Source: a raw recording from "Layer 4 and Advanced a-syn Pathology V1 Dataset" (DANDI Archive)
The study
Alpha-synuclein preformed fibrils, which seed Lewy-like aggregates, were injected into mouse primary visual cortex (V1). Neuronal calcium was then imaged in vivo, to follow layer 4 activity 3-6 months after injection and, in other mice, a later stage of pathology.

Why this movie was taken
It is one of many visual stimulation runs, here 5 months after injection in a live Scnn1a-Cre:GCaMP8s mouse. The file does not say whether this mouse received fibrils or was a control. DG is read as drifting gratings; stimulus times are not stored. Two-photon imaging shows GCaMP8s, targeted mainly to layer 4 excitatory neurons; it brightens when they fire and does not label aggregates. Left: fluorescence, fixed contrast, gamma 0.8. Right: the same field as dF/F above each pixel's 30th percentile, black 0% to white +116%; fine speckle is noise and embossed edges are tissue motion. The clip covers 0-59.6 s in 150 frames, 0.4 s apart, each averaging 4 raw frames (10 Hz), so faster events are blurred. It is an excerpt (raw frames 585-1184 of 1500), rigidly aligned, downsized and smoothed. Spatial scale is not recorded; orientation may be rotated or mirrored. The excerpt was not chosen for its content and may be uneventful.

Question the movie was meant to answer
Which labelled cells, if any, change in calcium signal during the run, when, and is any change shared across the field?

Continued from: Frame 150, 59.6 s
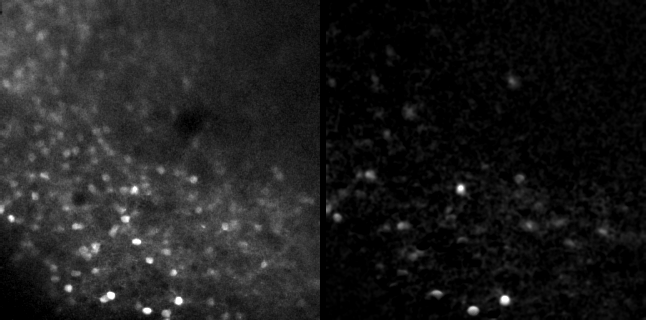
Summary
Layer 4 excitatory neurons relay thalamic input into V1. Spike bursts open their calcium channels, GCaMP8s brightens, and the signal fades as calcium is cleared. Here small, changing sets of neurons fired against a mostly quiet population. Bursts were staggered from 0 to 2.8 s, then activity passed between sets at 3.2-4.0 s. The strongest overlap came at 15.2-17.2 s, when a central neuron, cells near it, outer-edge cells and lower-margin cells were active together. They wound down separately as upper-cluster neurons rose together at 20.4-21.2 s; this rise and another at 28.8-29.2 s involved more cells, mostly more weakly. Strong individual bursts included some with thin processes, probably dendrites (24.4, 27.6, 32.4 and 58.8 s). Adjacent cells, such as the touching pair and the upper-half pair, repeatedly took turns. Later firing came as single cells and brief local groups, including an outer-edge pair at 46.4 s and upper-edge cells at 55.2-56.4 s. At 59.6 s the central neuron was strong again. Tuned visual responses or spontaneous firing could produce this turnover.

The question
Partly answered. Many individual neurons clearly change: the central neuron is raised at 0.0 s and strong at 15.2-16.8 and 58.8-59.6 s, an outer-edge cell is strong from 13.6 to about 20 s, and different cells lead at 25.2 and 45.2 s. Sharing is limited to subsets, best at 16.4-17.2 s, where the group stays raised while the background falls. No field-wide neural event is established: the diffuse swings are about equally large (SD 6-8%) in the darkest and brightest tissue, and swings of similar size appear in another run of this mouse and in mouse 1151, so an imaging brightness change is likelier. Sparse-side haze at 45.6-46.0 s exceeds that swing by 15-18%, but coincides with motion. Without stimulus times, responses cannot be tied to gratings; without treatment or a comparison mouse of known treatment, nothing can be attributed to alpha-synuclein.

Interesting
First, one group seems to recur. Eight of the eleven neurons clearly active at 15.6-17.2 s were also active at 4.4-5.6 s, and six were active at 58.8-59.6 s, including the central neuron, three lower-margin cells and an outer-edge cell. Both resemblances exceed those in time-shifted traces, although the windows were picked by eye. This could be a recurring ensemble, as described in layer 2/3 of visual cortex (PMC8376248), or a repeated grating. Confidence is moderate for the recurrence but low for the cause: tissue structure outside the active somata also changes with the active set, so small focal-plane shifts or neurite activity may contribute. Align all 1500 raw frames to stimulus times and correct for depth.

Second, thin processes lose signal before their bright somata (24.4-24.8, 27.6-28.8 and 58.8-59.6 s). Faster dendritic clearance could explain this; confidence is low to moderate, since focal shifts could hide thin processes. Faster volumetric imaging with a calcium-independent marker would test it.

Third, strong labelling did not mean silence. The ten somata with the brightest baselines each rose by at least about 47% at some time, although several of the next brightest stayed below 40%. Those may express more indicator, hold high calcium or fire so steadily that the percentile baseline hides it. Confidence in the cause is low. Lifetime calcium imaging or targeted recording, followed by aggregate staining, could distinguish these and test any pathological link.

